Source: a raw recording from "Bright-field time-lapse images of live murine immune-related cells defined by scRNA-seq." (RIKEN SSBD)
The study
The depositors filmed single live mouse cells, then isolated each with an automated cell picker and assigned its type by single-cell RNA sequencing. One set covers three cell lines (T cell, leukemia, hematopoietic progenitor), the other primary blood mononuclear cells (CD4+ T, CD8+ T and B cells).

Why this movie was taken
It is one of many recordings in a collection pairing label-free images with sequencing-defined cell types; it was not chosen for a particular event. This cell was typed as the hematopoietic progenitor line; the three lines were apparently imaged as a mixture (inferred from the file name). Greyscale bright field, Nikon Ti2-E, 20x objective, one focal plane, no marker: brightness is optical contrast and depends on focus. 30 frames, 1 min apart, 0 to 29 min. The field is a 32 x 32 µm crop, enlarged 4x (bicubic) from 100 x 100 px to 0.08 µm per pixel, with one fixed contrast and no frames dropped or averaged. The crop appears re-centred on the cell in each frame (inferred), so travel across the dish cannot be read. No treatment or stimulus is recorded; medium, temperature and substrate are unknown.

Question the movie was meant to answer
What do the outline, size and internal texture of a cell of this type look like in bright field, and do they change over 29 min?

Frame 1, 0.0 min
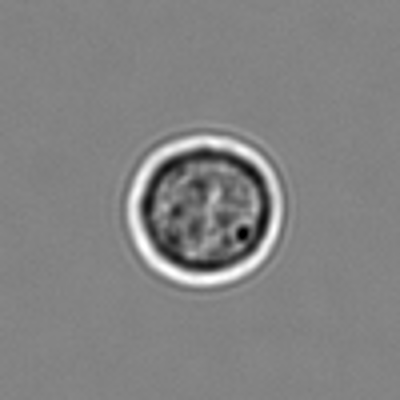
This is a single mouse hematopoietic progenitor from a cultured line, a blood-forming cell type that usually grows in suspension. Such cells typically have a large nucleus within a thin layer of cytoplasm holding mitochondria, vesicles and the occasional lipid droplet. Beneath the membrane, an actin-myosin cortex sets surface tension. Even tension rounds a weakly attached cell, whereas local actin assembly or weakening of the cortex would push out ruffles, protrusions or blebs. With no stimulus recorded, the movie probes baseline behaviour: whether the cell holds its shape and how its organelles rearrange over 29 minutes.

At the start the cell is rounded and apparently intact, about 10-12 µm across depending on where the edge is placed within the focus-dependent rim. It has no leading edge or tail, so it is not polarized for crawling, though slight flattening and a small irregularity at one edge suggest that the cortex is not perfectly uniform. Its interior is finely mottled, as expected from organelles and chromatin overlapping in one focal plane, and no nuclear boundary can be drawn with confidence. One compact, roughly 1 µm body near the periphery is probably a lipid droplet or dense vesicle. Rounding alone does not indicate mitosis; no chromosome plate or furrow is evident.

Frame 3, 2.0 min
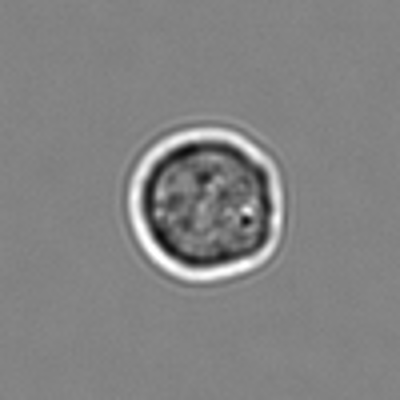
The progenitor's cortex has begun to deform on one side, the first clear departure from its even, rounded state. The cell stays nearly round through 1 min, but by 2 min its edge beside the dense body forms a broad, low bulge several micrometres wide, bordered by a flattened stretch on either side. Its overall width barely changes, so this looks like local reshaping rather than swelling. Uneven actomyosin tension or local actin assembly probably drives it; without a marker, a shallow bleb and an early protrusion cannot be told apart, and one frame does not establish polarity.

The dense body shifts about 2 µm along the periphery in the first minute (some 34° around the cell centre), then moves about two-thirds of the way back. The surrounding mottling turns in the same sense in the first minute, by about 15°, and less certainly turns back in the second. Rocking of the whole contents therefore explains this better than transport of one organelle, although the unequal angles leave room for tilt or some local movement. A bright spot now lies against the body, either a neighbouring vesicle or the same body at a different focal height.

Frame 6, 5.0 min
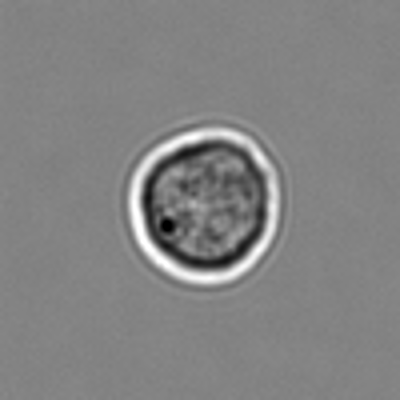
The progenitor keeps remodelling its surface without committing to a front. The bulge beside the dense body is gone by 3 min, when the cell is bluntly angular. At 4 min it is nearly round with a small notch, and by 5 min other stretches have flattened. Overall size barely changes, which favours shifting cortical tension, perhaps with brief actin assembly, over swelling or sustained polarity.

Assuming it is one body throughout, the dense body now crosses to the opposite side of the cell, travelling about 1 µm in the first minute and roughly 3 µm in each of the next two. This steady direction exceeds what diffusion of a micron-sized body in crowded cytoplasm would probably give. The contents appear to carry it: from 2 to 3 min the whole mottling turns the same way by about 18° while the body turns 12°. In the next minute the match is weaker, about 40° against the body's 63°, and by 5 min a shared turn cannot be confirmed. Rolling of the cell or rotation of its interior therefore probably contributes, with tilt, flow or local transport able to supply the rest. The bright spot beside the body becomes a surrounding ring, then fades as the body darkens, favouring a change in focal height over a separate vesicle.

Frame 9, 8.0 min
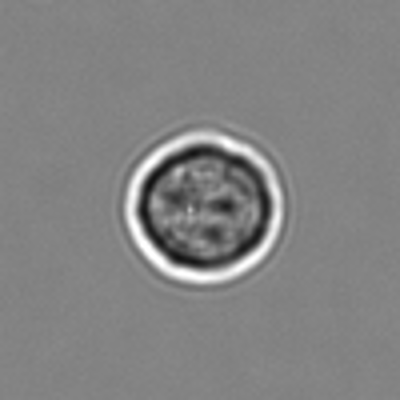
The progenitor's dense body drops out of view between 5 and 6 min, probably by moving above or below the focal plane. At 6 min only a small, faint spot remains, slightly inward from its last position, and no equally dark body is seen at 7 or 8 min. A lipid droplet this size would not normally be consumed within a minute. Release of a vesicle is harder to exclude, but nothing appears outside the cell.

The remaining contents keep their arrangement better than the dense body does. Between 6 and 7 min the mottling turns as a group by roughly 40°, opposite to the body's earlier sweep, then nearly holds its place to 8 min while some patches coarsen and darken. Such a shared turn supports rolling of the cell or rotation of its interior, and a tilt during it could take the body out of focus. The patches could be clustered organelles or chromatin; their identity is unknown.

The cortex keeps making brief local deformations: a blunt corner beside a flattened stretch peaks at 6 min and subsides by 7, then a shallow notch appears at 8. Overall size stays similar, and no lasting front forms.

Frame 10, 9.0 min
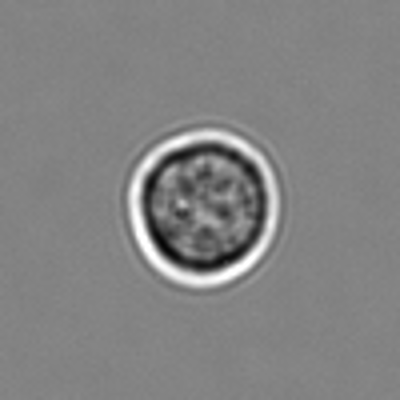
The progenitor's contents turn together by about 24°, opposite to the turn at 7 min, which fits rocking of the cell or of its interior. Several coarse patches at 8 min have smaller, sharper counterparts at 9 min displaced around the cell centre by similar angles, so the pattern has moved as a group while also changing focal height or tilt. About six dark foci, each around 1 µm, are now visible. Mouse nuclei often contain several compact heterochromatin clusters, and nucleoli or organelles could look similar, so the foci remain unidentified. One sits against a brighter spot that was already visible at 8 min and appears to have turned with the rest, resembling the earlier dense body and its companion. It could be that body returning toward focus, but the gap in tracking prevents a firm match.

The cortex smooths out the shallow notch seen at 8 min, so that deformation lasted no more than a minute or two. The cell goes from very slightly wide to very slightly long, by roughly half a micrometre on each axis, with one low shoulder remaining. Opposite changes on the two axes fit shifting cortical tension better than swelling, and still no front forms.

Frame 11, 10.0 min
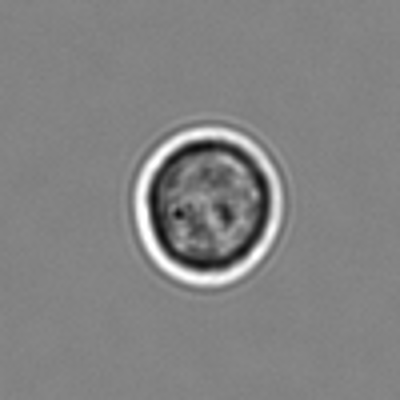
The progenitor again shows a compact, very dark body well inside its edge, about where the paired dark focus and bright spot lay at 9 min. The focus has darkened, its bright companion is gone, and it has moved outward relative to the cell by only about half a micrometre. The earlier dense body darkened in the same way by 5 min, so this strengthens the idea that a lipid droplet or dense vesicle has returned toward focus, although its identity across the gap remains inferred.

A second focus, about 3.5-4 µm away, also persists and looks larger and darker, while several others blur into diffuse patches. Two foci nearly holding their places argue against a large roll in this minute; a small tilt, a height change or local organelle movement would suffice.

The cortex relaxes the remaining low shoulder into a smooth, slightly oval outline. Overall size is essentially unchanged, with no front or furrow, consistent with cortical tension becoming more even.

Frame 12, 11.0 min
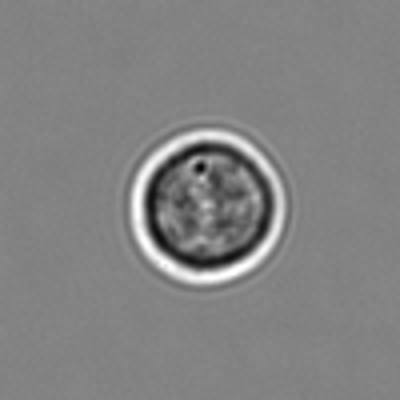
The progenitor's dense body is on the move again, if the single compact dark spot in each frame is the same lipid droplet or vesicle. It shifts about 4 µm in this minute, roughly a quarter turn around the cell, and now lies just beneath the cortex. Its old site holds only diffuse mottling, and a small bright spot again adjoins it. The average, about 0.07 µm/s, resembles the mean speed measured for lipid droplets in microglia (PMC12727127), so transport could account for it, as could cytoplasmic flow.

The rest of the contents appear to turn the same way, but only by about 30°, and the second focus has a plausible counterpart that turned by about 25°. A modest shared turn probably supplies part of the body's movement. A roll about a tilted axis or added local transport could supply the rest; alternatively, one body left focus while another entered it.

The cortex loses its oval shape, shortening slightly along one axis and widening along the other, with shallow flattened stretches and blunt corners returning. The evenness at 10 min was therefore brief. Overall size is nearly unchanged, consistent with redistributed cortical tension rather than growth or a crawling front.

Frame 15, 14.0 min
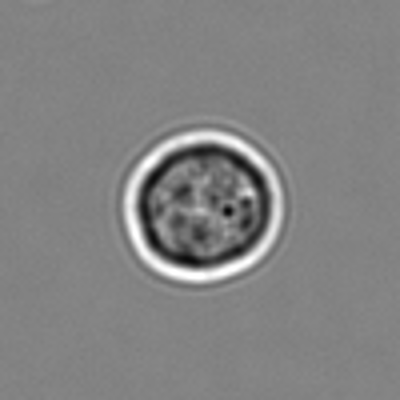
The progenitor's dense body, probably still the same lipid droplet or vesicle, continues around the cell but slows sharply and drifts inward. Relative to the cell centre, it shifts roughly 3.4 µm in the first minute, 2 µm in the second and less than 1 µm in the third, ending about 1 µm deeper. It fades beside a bright spot, gains a bright ring, then darkens again, repeating the earlier sequence and fitting another change in focal height.

The contents probably turn with it in the first minute, by about 45° against the body's 67°, and a coarse patch across the cell seems to follow. In the second minute only the peripheral mottling may do so; that patch stays within about 1 µm of its place from 12 to 14 min and does not follow the body's arc. Rigid in-plane rotation therefore does not fit the whole interval. A roll with tilt, or flow carrying peripheral contents past deeper ones, fits better, and local transport remains possible. Two more dark foci appear near the cortex by 14 min, of unknown identity.

The cortex keeps shifting its flattened stretches and blunt corners, leaving the cell about half a micrometre longer on one axis, without a front.

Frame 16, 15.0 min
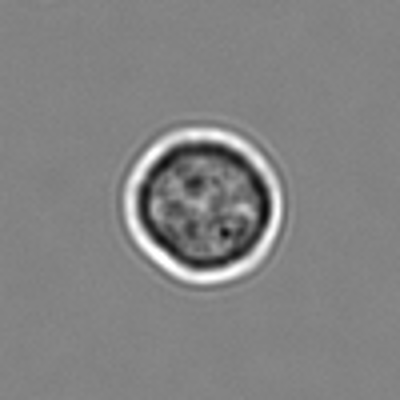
The progenitor's contents now turn together, with several landmarks moving in step. The dense body, probably the same droplet or vesicle, moves about 1.9 µm, sweeping some 40° around the cell centre and ending somewhat closer to the cortex. The coarse patch across the cell turns in the same sense, as do two other soft patches, the bright spot and the dark foci near the cortex. The mottling as a whole turns by about 25-30°, at depth as well as near the edge.

Motor transport of one organelle would not move structures on opposite sides together, so in-plane rotation explains this interval best. Rolling of a weakly attached cell is the simplest cause, but rotation of the nucleus and cytoplasm inside a stationary cortex is possible. The body's larger angle leaves room for some tilt or local movement.

The outline gives no decisive answer, because the cortex is reshaping as well: a long flattened stretch with a blunt corner appears on one side. Overall size barely changes and no front forms.

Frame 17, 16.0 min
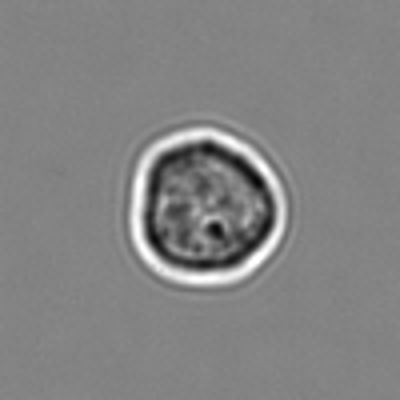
The progenitor's cortex is reshaping more strongly. The flattened stretch seen at 15 min has rounded out, while new flat stretches meet at a distinct blunt corner across the cell from the dense body, leaving a roughly five-sided outline. Overall size changes by no more than a few tenths of a micrometre. Uneven cortical tension or a small patch of actin assembly could raise such a corner, but nothing extends from it as a protrusion.

Inside, the shared turning continues at a slower pace. The dense body, probably still the same droplet or vesicle, shifts about 1 µm relative to the cell centre, mostly inward, and turns by only about 13°. The surrounding mottling turns the same way by about 12°, so a small turn common to the contents, with some tilt to bring the body inward, fits well. The body also looks larger and is partly ringed by brightness, favouring another change in focal height over growth. The outline does not match a simple turn of the 15 min shape, so cortex and contents are at least partly changing independently.

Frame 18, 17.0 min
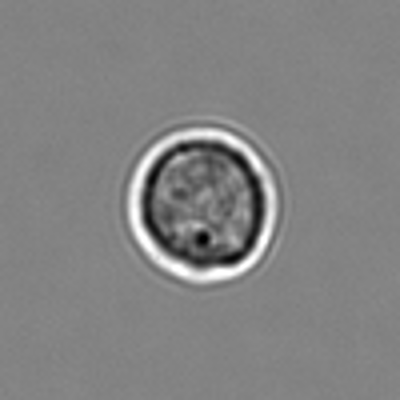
The progenitor's cortex relaxes most of its angular shape within a minute. The blunt corner opposite the dense body rounds out and the flat stretches soften, so that corner was transient and did not mature into a protrusion. The outline narrows by roughly 0.6 µm along one axis and only a few tenths along the other. Tension rounding the cell up and making it taller could do this without volume loss, though a focus change could contribute. A small point with shallow flats now marks the edge nearest the dense body, with no sign that the two are linked.

The contents again turn together, and faster than in the previous minute. The dense body, probably the same droplet or vesicle, sweeps about 25° and moves some 0.8 µm outward, while the mottling near the edge turns 30-35° the same way. The close match supports rolling or internal rotation; deeper mottling changes too much to follow, so some tilt is likely. The body also becomes more compact and darker, again suggesting a height change.

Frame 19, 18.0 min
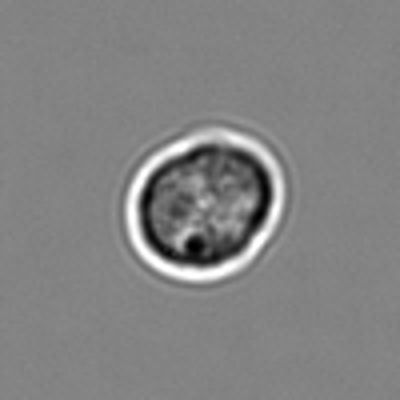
The progenitor's cortex reverses last minute's rounding, flattening and slightly indenting two opposite sides, so the cell becomes oblong on a slant between them. It widens by nearly 1 µm along the axis that narrowed most at 17 min, with almost no change at right angles, consistent with a reversible redistribution of tension and height. The small point beside the dense body smooths out, while a low corner appears across the cell. The dense body turns only slightly, so whole-cell rotation cannot have carried the point there. A weak spot in the cortex or brief actin assembly could raise this corner. The paired indentations are too shallow to call a furrow, and no chromosome plate is seen.

The dense body, probably still the same droplet or vesicle, continues around the cell by about 15° and moves roughly 0.6 µm outward. It looks larger and darker, more likely from a height change than growth. The soft patches do not clearly turn with it, so this interval suits tilt or local flow better than rigid rotation.

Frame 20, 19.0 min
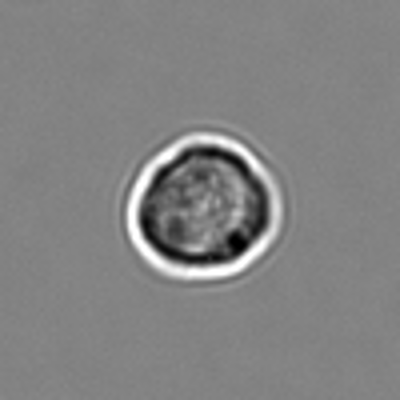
The progenitor's contents reverse their direction of turning. The dense body, if it is the same droplet or vesicle, swings back about 55° around the cell centre (roughly 3.5 µm), opposite to its sweeps since 10 min, and ends about 0.4 µm farther out, against the cortex. A soft patch on an adjacent side turns the same way by about 25°, as does the mottling near the edge. A partial roll plus tilt, or cytoplasmic flow carrying the body faster than other contents, fits this better than rigid rotation. A reversal also argues against steady one-way circulation.

A curved boundary now shows inside the cortex on the side nearest the body's new position, enclosing finer mottling. It could be the edge of a nucleus, with the body in the cytoplasm outside it, but internal focus effects could produce a similar arc.

The cortex loses the slanted oblong shape, shortening by about half a micrometre or more on its long axis and becoming bluntly five-sided. One shallow indentation persists nearby while another appears elsewhere. These could be partly carried by a roll, but their shifts do not match a single turn, so local tension changes probably contribute. No front or furrow forms.

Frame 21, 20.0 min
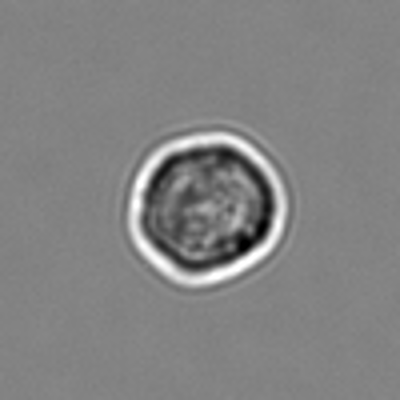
The progenitor's contents almost stop after their large swing. The dense body stays against the cortex, shifting only about 0.3 µm relative to the cell centre, if it is the same droplet or vesicle, and much of the mottling also holds its place, turning by less than about 10°. The motion is therefore episodic, as expected from an occasional roll or burst of flow rather than steady transport. Some details do change: the coarse patch on the adjacent side fades, a broader one shows nearer the centre, and small foci appear near the cortex. With the pattern otherwise nearly fixed, a slight tilt, a focus change or local rearrangement would suffice.

The curved boundary inside the cortex near the body persists in part, modestly supporting a nuclear edge, although similar fine arcs elsewhere could be optical.

The cortex smooths both indentations and raises a blunt corner between two flat stretches, one beside the body. The outline enlarges by roughly 0.3 and 0.6 µm on its two axes. Slight flattening against the substrate or a focus change could do this without swelling. No protrusion extends from the corner.

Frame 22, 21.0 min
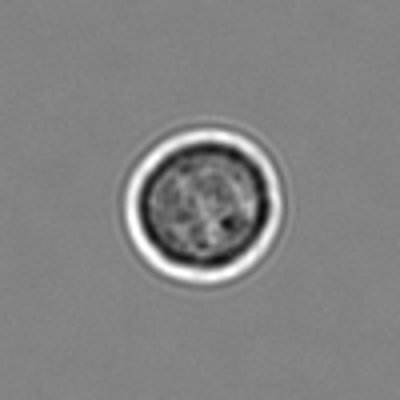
The progenitor's cortex rounds up again, smoothing the blunt corner and its flat stretches into the most even outline since about 10 min. One axis shortens by roughly 0.3 µm and the other hardly changes, so surface tension has probably become more uniform without a clear change in volume. The 20 min corner was therefore another transient deformation.

The dense body, probably the same droplet or vesicle, leaves the cortex and moves about 1.5 µm toward the cell centre, with little turning around it. It also looks smaller, with a grey patch on its outer side. A tilt of the cell could carry a peripheral body inward over or under the nucleus in projection; inward transport or flow would look similar.

The mottling changes to several separate dark foci, resembling 9 min, which fits a tilt or focal-height change, although their identity remains unknown. The curved internal boundary can no longer be followed, weakening its reading as a nuclear edge.

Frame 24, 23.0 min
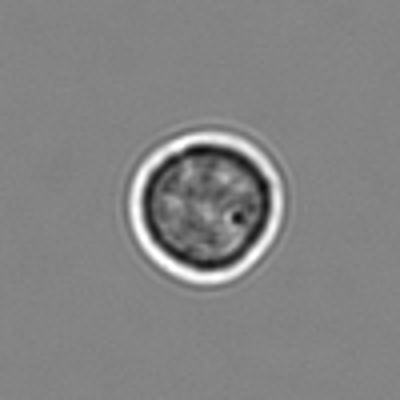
The progenitor's dense body shows another short move followed by a near-pause. If it is the same droplet or vesicle, it shifts about 1 µm by 22 min, partly outward and about 20° around the cell centre, then only about 0.2 µm by 23 min. A fainter neighbour stays on its cortical side, as a grey patch, then a dark extension, then a small separate focus. This suggests a second organelle moving with it, though a focus change could alter their apparent separation. The body becomes more compact, with brightness on its inner side. The deeper mottling also keeps much of its arrangement from 22 to 23 min, so the contents pause along with the body; the peripheral mottling changes more, as a small tilt or local rearrangement would allow. Curved lines reappear inside the cortex at 22 min, but several run roughly parallel, so they do not securely mark a nuclear edge.

The cortex narrows the cell by about half a micrometre along one axis, then partly relaxes. By 23 min it has a small step-like notch, a blunt corner and a flat stretch near the body, consistent with shifting tension. No protrusion or front forms.

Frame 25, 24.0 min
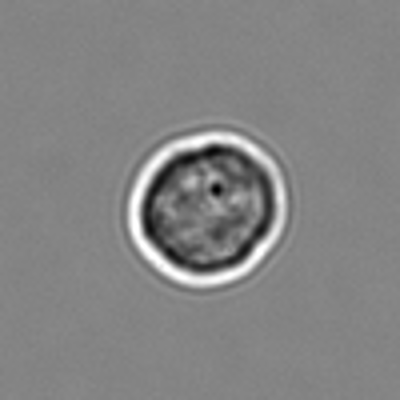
The progenitor's contents turn together abruptly after their near-pause. The dense body, if it is the same droplet or vesicle, travels about 3 µm, sweeping nearly a quarter turn around the cell centre and ending about 1 µm deeper. The mottling turns the same way by about 60°, by a similar angle near the centre and near the edge. Transport of one organelle would not carry the whole pattern, so rotation of the contents is the main event, with some tilt or local movement to explain the body's larger angle and inward shift. The fainter neighbour no longer accompanies the body, weakening the idea of a linked second organelle.

The outline does not clearly follow: the cortical notch, if the same one, stays near its place, deepening and broadening, and the flat stretch near the body's former position dips into a shallow indentation. The interior may therefore have turned within the cortex, although a rolling cell whose cortex reshaped at the same time would look similar. The outline enlarges by about 0.3-0.5 µm on each axis, consistent with slight flattening or a focus change rather than clear swelling. No protrusion, front or continuous furrow appears, so shifting cortical tension remains sufficient.

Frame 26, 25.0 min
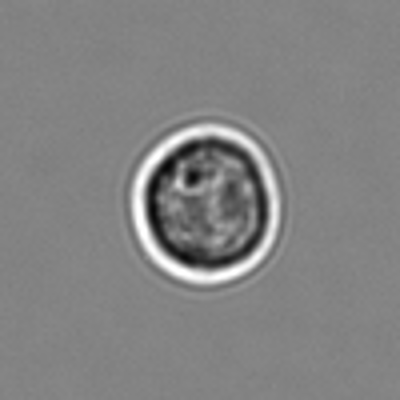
The progenitor's contents turn again in the same direction, and its edge now appears to turn with them, so partial rolling of the whole cell fits this interval. The dense body, if the same droplet or vesicle, moves about 1.9 µm (roughly 50° around the cell centre) and ends about 0.8 µm farther out. The mottling turns by about 55°, near the centre as well as near the edge. The former notch and indentation have plausible counterparts, as softer flat stretches some 40-55° farther around. These edge matches are tentative, because the cortex also reshapes. The body's larger, bright-ringed look again suggests a new focal height, so some tilt is likely too.

The cortex smooths most of its unevenness, leaving a slightly tapered oval about 0.7 µm narrower and 0.4 µm longer. Opposite changes on the two axes fit redistributed tension, perhaps with some turning of the outline, and the filling of the 24 min indentations shows they were not an early furrow.

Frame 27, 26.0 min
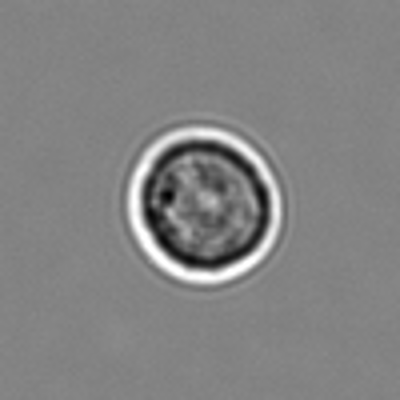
The progenitor's contents turn for a third minute in the same direction and at a similar rate. The dense body, if the same droplet or vesicle, sweeps about 50° around the cell centre (roughly 2.4 µm) and ends about 0.7 µm farther out, near the cortex. The mottling turns by about 55°, near the centre as well as near the edge, so the pattern moves almost as a rigid whole. Local transport of one organelle would not explain this, although internal rotation could. The body loses most of its bright ring, so some tilt or height change is likely.

The cortex's tapered oval now leans in the same direction, its long axis turned by about 35°. This is the best evidence that the outline is carried by a roll, but the smaller angle means that cortical tension is reshaping it as well, or that the cortex lags behind its contents. Overall size barely changes, and a slight irregularity near the body does not deepen into a furrow or extend as a protrusion.

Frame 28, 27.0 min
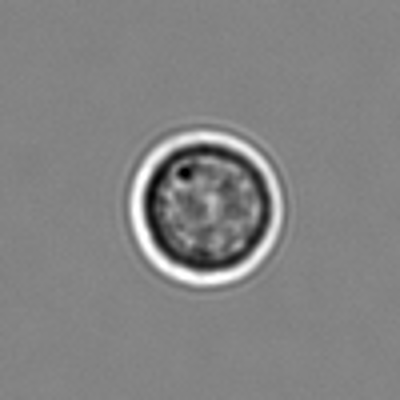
The progenitor's contents reverse, turning back by almost as much as they advanced in the previous minute. The dense body, if it is the same droplet or vesicle, swings back about 44° around the cell centre (2.4 µm) at nearly the same depth, close to the orientation it had at 25 min. The mottling turns back with it by about 48°, near the centre as well as near the edge, so this is rotation of the contents as a whole rather than movement of one organelle. A reversal this large within a minute argues against steady one-way circulation and suits a weakly attached cell rocking to and fro, perhaps in moving medium; an internal rotation that changed direction is not excluded. The body is crisper, and its fainter neighbour is no longer distinct, fitting some tilt or height change.

The cortex rounds the tapered oval into a nearly circular outline with little change in overall size, consistent with more even tension. With so few landmarks left on the edge, the outline cannot show whether the cortex turned back too. A shallow irregularity on the side away from the body stays nearly in place, which could mean that the cortex did not turn or that it re-formed a similar feature there.

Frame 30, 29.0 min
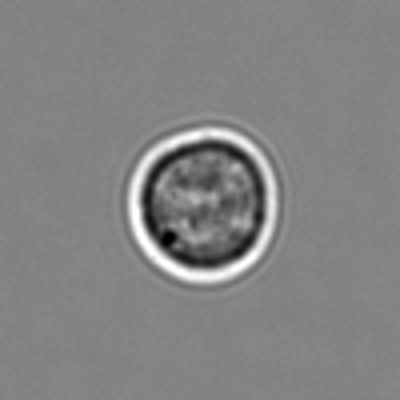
The progenitor ends the movie with its contents rotating together once more, having resumed the direction of 24-26 min after the reversal at 27. The dense body, if still the same droplet or vesicle, hugs the cortex and turns about 38° by 28 min, then about 62° (roughly 4 µm) by 29. The mottling turns the same way by about 38° and then 50°, and deeper contents join in: a soft dark patch across the cell moves round and the bright central streak swings toward crosswise. With the reversal counted, the net turn of the body since 23 min is about two-thirds of a circuit.

The cortex becomes bluntly polygonal at 28 min, with a notch near the body, then mostly smooths out. One flat stretch has a plausible counterpart about 60° farther around, but the notch has none, so rolling of the whole cell with cortical remodelling and internal rotation both remain possible.

Over 29 minutes, this cell keeps a similar size but repeatedly changes outline and texture, without a lasting front or division.

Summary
This hematopoietic progenitor behaves as a rounded, weakly attached cell. Its actomyosin cortex probably keeps it rounded through surface tension, and small imbalances in that tension would deform the edge. It stayed about 10-12 µm across while its outline repeatedly changed: a bulge at 2 min, smoothing by 10, a five-sided shape at 16, a slanted oblong at 18, rounding at 21, indentations at 24 and a nearly round outline at 29. Most features lasted one or two minutes, and none became a front or furrow.

The contents turned together, in bursts and in both directions. A dense body, probably a lipid droplet or vesicle, disappeared from focus around 6 min and apparently returned by 10. It moved one way around the cell at 1-5 and 10-18 min, swung back at 19, and advanced in that opposite sense during 23-29 min except for a reversal of about 45° at 27. In most minutes the surrounding mottling turned the same way by a similar angle, most clearly at 3, 15 and 24-29 min. This favours rolling or internal rotation over transport of one organelle.

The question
The movie answers the descriptive question clearly for this one cell and only partly for the cell type. The outline is round to bluntly angular and changes within minutes (compare 0, 10, 17 and 23 min). Size is stable: the axes mostly vary by about 1 µm, without a sustained trend, and focus affects the measured edge. The texture is mottled, usually with one compact dense body. It looks rearranged from frame to frame, but much of that change is the same pattern turned by 10-60°, with tilt or height changes adding to it, rather than new internal structure. One cell without markers or a z-stack cannot show what is typical of progenitors or what distinguishes them.

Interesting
1. The contents turn episodically, by up to about 60° per minute, and reverse (7, 19 and 27 min). This could be passive rolling in moving medium, or active cytoplasmic or nuclear rotation; the reversals suit passive rocking but do not prove it. I am confident of shared turning but not of its cause, because the outline follows clearly only around 25-26 min. Surface beads plus a nuclear dye, filmed every few seconds, would separate these; fixed cells would reveal passive drift, and blebbistatin or nocodazole would test motor dependence.

2. The cortex keeps deforming without polarizing (2, 16, 18 and 24 min). This could reflect fluctuating myosin tension or brief actin assembly at baseline. I am confident of the shape changes but not the mechanism. Actin and myosin reporters, with blebbistatin or Arp2/3 inhibition, would test it, as would adding a chemoattractant.

3. One dense body of about 1 µm predominates and changes appearance, probably with focal height. It may be a lipid droplet, lysosome or other vesicle; its identity is unknown, and its continuity after 6 min is inferred. BODIPY and LysoTracker with z-stacks would identify and track it, and a survey of sister cells would show whether it is common.

